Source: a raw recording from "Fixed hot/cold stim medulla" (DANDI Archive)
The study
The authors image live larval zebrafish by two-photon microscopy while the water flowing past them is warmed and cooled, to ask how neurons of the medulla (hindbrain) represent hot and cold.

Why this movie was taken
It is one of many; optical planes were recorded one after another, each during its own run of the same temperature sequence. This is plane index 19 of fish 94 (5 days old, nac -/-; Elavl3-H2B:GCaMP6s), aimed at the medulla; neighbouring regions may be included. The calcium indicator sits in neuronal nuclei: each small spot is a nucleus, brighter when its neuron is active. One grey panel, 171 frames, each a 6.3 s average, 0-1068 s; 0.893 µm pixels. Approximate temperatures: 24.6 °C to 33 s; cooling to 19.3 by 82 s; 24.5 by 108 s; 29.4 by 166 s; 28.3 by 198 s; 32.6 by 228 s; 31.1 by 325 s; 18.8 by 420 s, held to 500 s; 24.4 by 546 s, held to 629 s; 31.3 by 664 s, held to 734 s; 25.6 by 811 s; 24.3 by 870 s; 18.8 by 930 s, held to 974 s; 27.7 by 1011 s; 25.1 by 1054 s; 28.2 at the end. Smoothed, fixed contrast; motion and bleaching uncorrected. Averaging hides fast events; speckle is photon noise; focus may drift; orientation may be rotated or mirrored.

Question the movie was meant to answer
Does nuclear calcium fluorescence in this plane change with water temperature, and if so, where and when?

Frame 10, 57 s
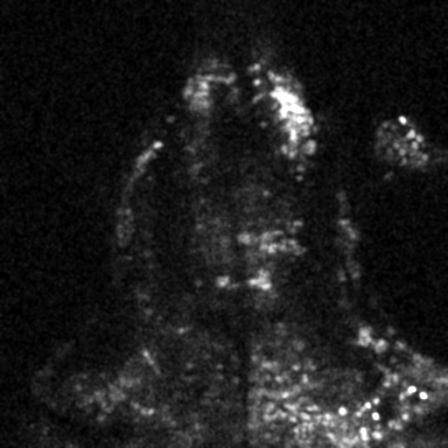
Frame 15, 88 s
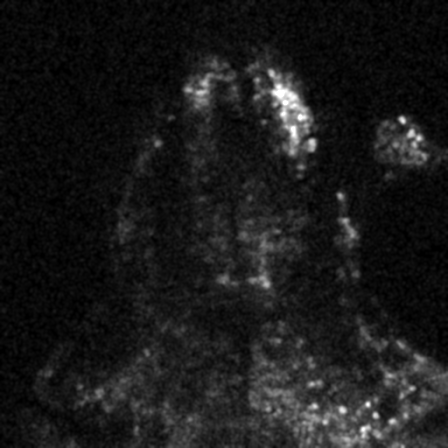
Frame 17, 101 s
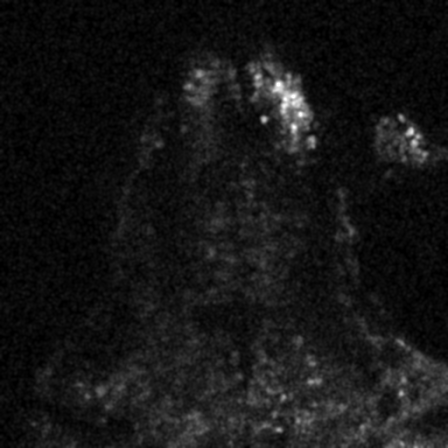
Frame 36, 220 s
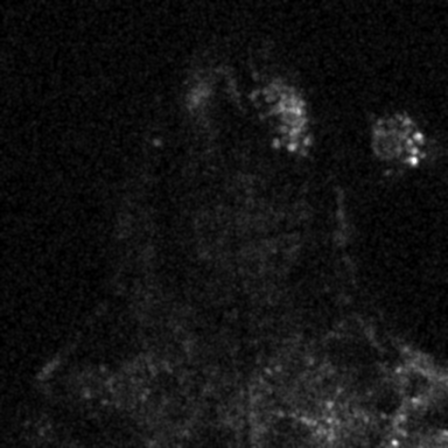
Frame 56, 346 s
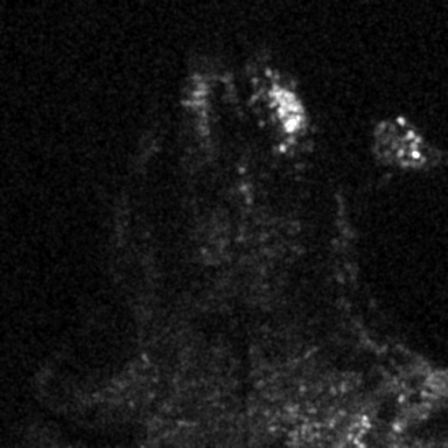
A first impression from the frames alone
Rostral brightness steps abruptly at the midline, and the step grows with cooling, which simple tilt does not explain. Seen: during cooling (57, 364-421, 823-911 s) many nuclei on the ganglion side brighten right up to a straight midline edge while the adjacent tissue across it stays dim. The step is weak in heat. Inference: a tilted plane changes depth gradually with distance from the midline, so it should give almost no difference between cells touching the midline. A step there favours lateralised drive, such as a turning command, one-sided sensory input or uneven water flow, or lateralised expression with shared temperature modulation. The patch caudal to the pair is biased to the same side.

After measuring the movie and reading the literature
Cooling brightens one brain side, sharply at midline
In one larval zebrafish, each of three coolings brightened most nuclei beside the midline on one side of a deep brainstem plane (14 of 17 at least doubled every time) but few just across it (3 of 14); whether this is a turning-related state, one-sided input or a tilted plane showing different cells on each side is untested.

Missing first: there is no tail recording, no inlet reversal, no anatomical stack and no matching plane in another fish, so the cause cannot be decided.

What is seen is a one-sided response to cooling with an edge at the midline. Of nuclei within 30 pixels of it, 14 of 17 on the image-right at least doubled over hot baseline in all three coolings, against 3 of 14 on the left. The gain jumps from 0.53 to 2.44 between nuclei 5-20 pixels either side and is fairly flat beyond. Raw R/L is about 3.1 in all three coolings and about 1.5-1.6 in heat; the right is the brighter side in all 171 frames. The largest of 185 candidate steps lies at the midline. This confirms the first reader's observation of the rostral step. The accompanying bias of the caudal patch is present in its average but not confirmed nucleus by nucleus (p=0.17).

Processing did not make it: one plane, not a projection; averaging and smoothing can only blur an edge. Drift is a real concern. R/L correlates -0.58 with vertical drift; cold frames exceed warm ones in 58 of 73 pairs matched within 1 pixel, but only 4 of 7 within half a pixel. Dependence on the direction of temperature change, which I first favoured, failed a matched test (13 of 38 pairs).

The reader argued that simple tilt cannot give a step beside the midline. The sharp edge supports this for uniform tissue, but tilt or anatomy that places different cell groups on the two sides remains possible. The sides do carry partly separate signals: left rostral tissue follows the left patch (0.58) and not the right (-0.06), while the right follows the right patch (0.88) and also the left (0.56). Left-led moments, relative to hot baseline, are few: 7 of 171 rostral frames by a corrected rank test, against 47 right-led, and none by a first correction. Six of the seven come during or just after warming, which different thermal tuning could also give. No antiphase was found.

I put a motor or turn-related state at 35%, one-sided sensory drive 25%, different cell groups 25%, drift 10%. The nearest paper opened, PMC10171858, describes left/right hindbrain activity that alternates more slowly in the cold; PMC4841782 maps ipsilateral turn-tuned neurons. What is left as new is a sharp, repeated, same-side response in one fish. It recurs more weakly in plane 16 (6 of 23 right, 0 of 18 left nuclei), and not in fish 73. The record is silent and no source paper was found.

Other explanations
1. One-sided sensory drive or uneven flow, ~25%. For: same side at 3 of 3 coolings in two planes. Against: caps on both sides rise alike (4.0x left, 3.5x right); plane 1 has a cluster favouring the other side. Inlet reversal not available.

2. Tilt or true anatomical asymmetry bringing different cell groups, with different thermal tuning, to the two sides, ~25%. For: one ganglion in view, right brighter even in heat, drift-dependent ratio, left-led moments tied to warming. Against: step about one nucleus wide, with flat profiles either side, where a modest tilt changes depth by only a few µm (inference); same sign in plane 16. My earlier statement that tilt cannot reverse the bias was too strong: it excludes shared tuning, not differing cell groups. Needs a stack.

3. Focal drift with temperature, ~10%. For: r=-0.58; the tightest match (0.5 px) is 4 of 7. Against: 58 of 73 at 1 px; drift alone would not put the edge at the midline. z drift not measured.

4. Lateralised expression with one shared temperature gain, ~4%. Against: normalised responses differ about fourfold across the midline.

5. Scan column, display, averaging or smoothing, ~1%. The movie is one plane, not a projection; averaging 15 frames and 1.3 px smoothing blur edges and cannot create a side difference; contrast is fixed and saturation 0.05%.

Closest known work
Nearest, opened (passages): PMC10171858. Left/right ARTR activity recorded at 18-33 °C; alternation is slower in the cold, mean activity falls as temperature rises. Same: hemispheric activity, stronger in the cold. Differs: ARTR alternates spontaneously; here one side is favoured at each cooling, in a ventral plane, with no antiphase shown. Left as new: only the sharp one-sided response to repeated cooling, in one fish, cause unknown.

Opened (passages): PMC4841782. Turn-tuned, mostly ipsilateral neurons in ARTR, rh4-6, inferior olive, near reticulospinal cells; weaker in tegmentum; nuclear GCaMP. No temperature change in the passages read.

Not opened (listings only): PMC8456632 (temperature and exploratory swimming); PMC8685292 (individual turn bias); PMC12262466 (lateral-line flow direction in hindbrain).

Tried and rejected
- Dependence on cooling direction rather than temperature: withdrawn; 13 of 38 matched pairs.
- Strong claim that the bias reverses: narrowed; 0 frames under the first correction, 7 rostral and 1 patch frame under the rank version; raw R/L never below 1.19.
- Caudal patch biased per nucleus: not confirmed.
- In-plane drift: reduced, not eliminated. My earlier position-matched pairs differed in temperature and were picked as closest.
- Fixed scan column: rejected. Smooth gradient: rejected.
- Antiphase between sides: not found.
- Generic step measure across movies: swayed by single bright nuclei and motion; not used.
- Bias in other fish: not supported.

